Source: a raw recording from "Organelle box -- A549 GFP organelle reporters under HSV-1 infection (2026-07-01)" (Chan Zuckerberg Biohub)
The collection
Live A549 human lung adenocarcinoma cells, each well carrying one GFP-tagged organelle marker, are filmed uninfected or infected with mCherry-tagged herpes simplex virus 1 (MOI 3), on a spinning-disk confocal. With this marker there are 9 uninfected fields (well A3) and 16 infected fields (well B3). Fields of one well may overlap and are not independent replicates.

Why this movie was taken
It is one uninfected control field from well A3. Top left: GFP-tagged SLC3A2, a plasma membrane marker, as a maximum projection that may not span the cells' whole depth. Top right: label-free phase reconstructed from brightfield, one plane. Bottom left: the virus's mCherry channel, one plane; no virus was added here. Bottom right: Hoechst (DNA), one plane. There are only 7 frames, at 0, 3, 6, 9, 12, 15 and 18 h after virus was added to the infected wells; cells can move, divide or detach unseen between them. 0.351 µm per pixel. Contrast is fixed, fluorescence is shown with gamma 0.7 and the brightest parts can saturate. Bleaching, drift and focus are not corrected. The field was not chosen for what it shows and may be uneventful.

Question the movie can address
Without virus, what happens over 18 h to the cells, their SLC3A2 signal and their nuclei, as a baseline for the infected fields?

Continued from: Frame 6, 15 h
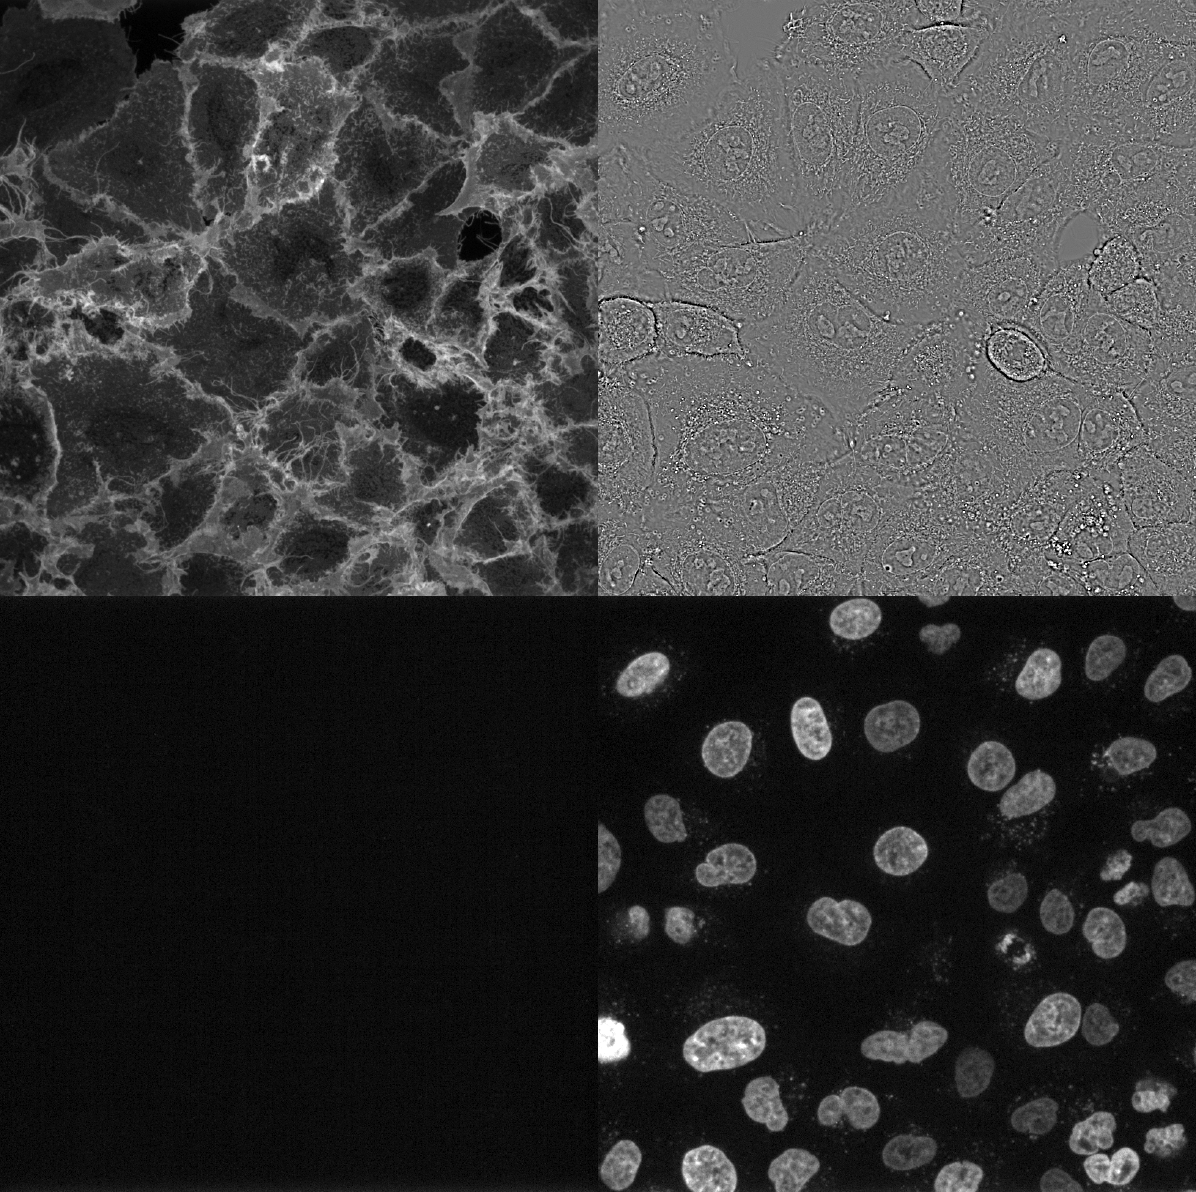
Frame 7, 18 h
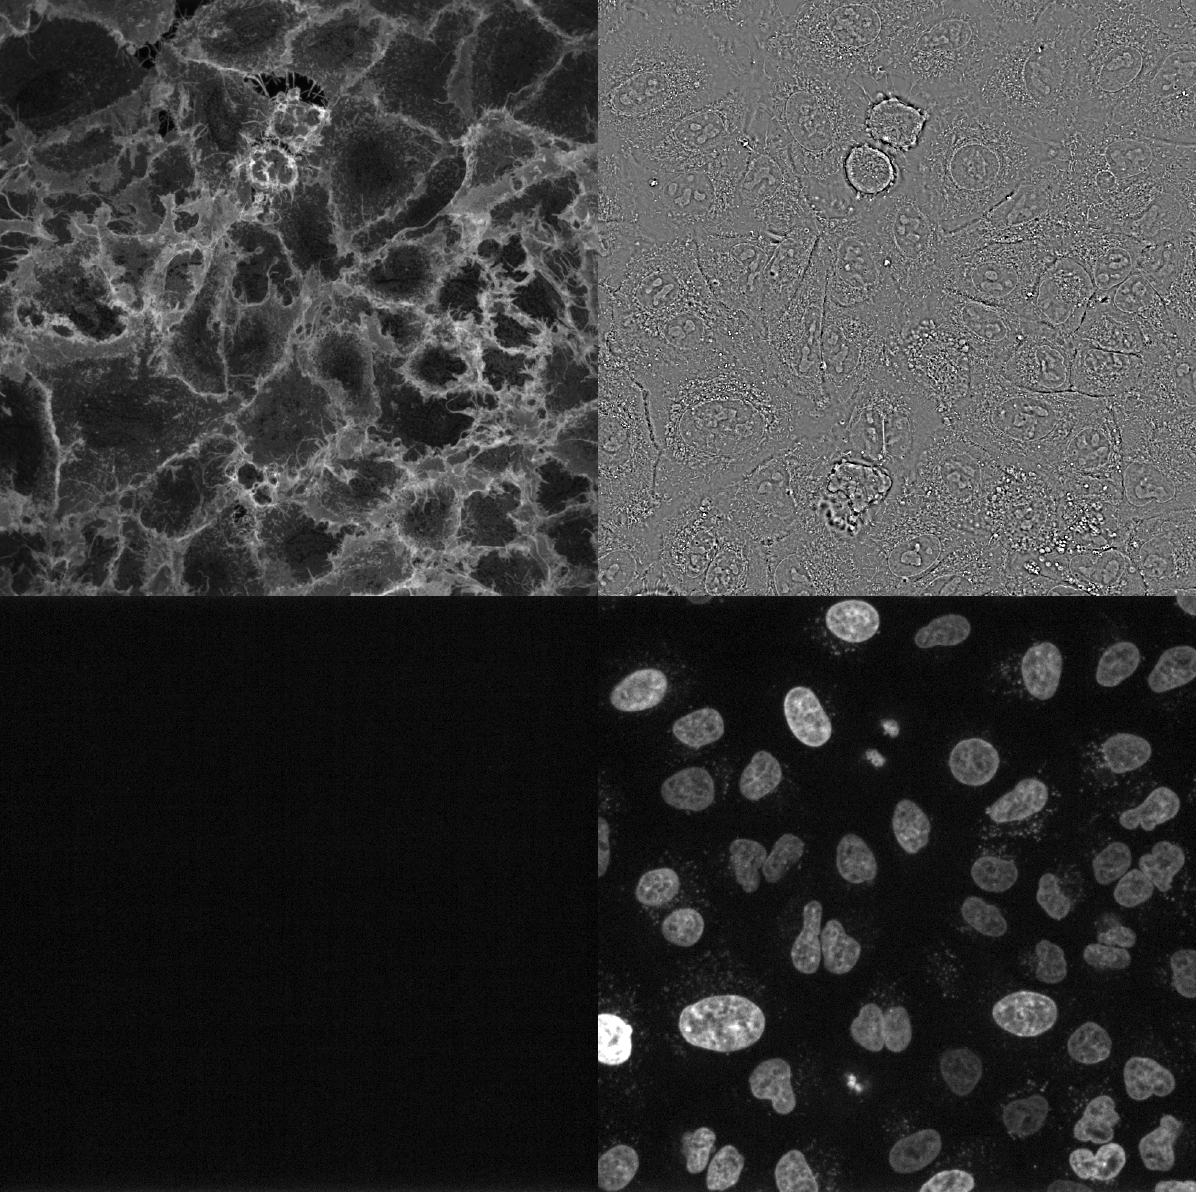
Without virus, division peaks in this last interval, in a nearly closed layer: SLC3A2-positive cells now cover almost the whole field. Near the top, a cell flat and in interphase at 15 h is now two rounded cells with small, condensed chromatin masses, consistent with telophase or cytokinesis; SLC3A2 marks their folded surfaces and fibres spanning the space left by retraction. The ring-stage cell has probably divided, since interphase nuclei now flank its site. Pairs of smaller nuclei also replace single ones in the upper left, lower left, centre, left of centre and right, most with an SLC3A2 boundary between them, so several cells probably divided entirely between frames. The bilobed nucleus left of centre is one of these; in contrast, no SLC3A2 boundary crosses the deeply cleft pair below the centre, which may be one lobed nucleus or a binucleate cell. The pair at the left edge has flattened with larger nuclei.

In the lower centre, the cell with the smaller companion nucleus has rounded, with compact chromatin and a rough, blebbed outline: mitosis or death, which one frame cannot separate.

Spreading cells have closed the upper-right opening. SLC3A2 persists, and its holes over cells visible in phase again suggest limited depth. mCherry stays dark, so rounding, irregular nuclei and SLC3A2 holes alone cannot indicate infection.

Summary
Uninfected A549 cells cycled and spread into a nearly closed layer, covering about 77% of the field at 0 h and over 99% at 18 h. SLC3A2, which from other work supports amino acid transport and integrin function (PMC10562705), marked their surfaces, contacts and fibres throughout. Islands with wide gaps and one mitosis at 0 h became more connected by 6 h. Three rounded mitotic cells at 9 h were succeeded by likely daughters at 12 h, when anaphase and telophase figures appeared. At 15 h a chromosome ring and small paired nuclei showed continuing division; by 18 h several more single nuclei had become pairs, and two rounded cells probably in late division lay near the top as the upper-right gap closed. Segmented nuclei plus mitotic chromatin masses rose from about 34 to about 58, mostly after 9 h and mainly through division, though migration across the borders also contributes. Dividing cells condensed their chromosomes, rounded up and kept retraction fibres, then flattened again. Mean SLC3A2 signal over the cells stayed within about 15%, but it became patchier over cell centres as the layer crowded.

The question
Partly answered. Without virus, cells divide (dividing cells at 0, 3, 9, 12, 15 and 18 h), spread and close gaps (0 to 18 h), and mCherry stays at background. Nuclei remain mostly in interphase, with lobes, buds and small companions from 0 h onward. SLC3A2 persists, but its signal over nuclei, relative to the rest of the cells, goes from about 0.7 at 0 h to 0.4 at 3 h, back to 0.6 at 6 h and down to 0.4 at 18 h, with clear holes at 15 and 18 h over cells present in phase. Limited projection depth probably explains many holes; bleaching, altered expression or internalisation cannot be excluded, so true SLC3A2 levels stay unresolved. Three other fields of the same well also gained nuclei and coverage while SLC3A2 held steady or rose, so a sustained SLC3A2 fall with retreating cells would depart from this baseline. Three-hour gaps hide whole divisions and possible deaths, and fields of one well set no independent rates.

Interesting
1. A lower-left cell keeps one large nucleus in every frame; its area grows from about 330 to 530 µm², and its outline smooths, without visible division, while the median nucleus stays near 200 µm². This could mean polyploidy, prolonged G2 or senescence. Confident of the enlargement in this plane, unsure of the cause, since focus and flattening affect area. Test with z-stacks, integrated DNA content, a FUCCI reporter and senescence markers.

2. Two lobed nuclei lie side by side at lower right from 3 to 18 h, near refractile granules. SLC3A2 separates them, so they are probably two neighbouring cells, likely daughters of the cell with one large, bright nucleus at 0 h. Lobing in both could reflect faulty chromosome segregation or nuclear reassembly. Fairly sure of two cells, less sure of their origin, because the division was not seen. Test with filming every few minutes, lamin and centromere labels.

3. A cell with a companion nucleus, clear from 6 to 15 h, is probably the one rounded and blebbed at 18 h with compact chromatin. The companion could be a large micronucleus, and the rounding mitosis or death. Another cell with a companion, at lower right, apparently divided between 12 and 15 h, so mitosis is plausible. Identity fairly likely, fate unknown. Test with faster, longer imaging, lamin and centromere labels, phospho-histone H3 and a caspase reporter.

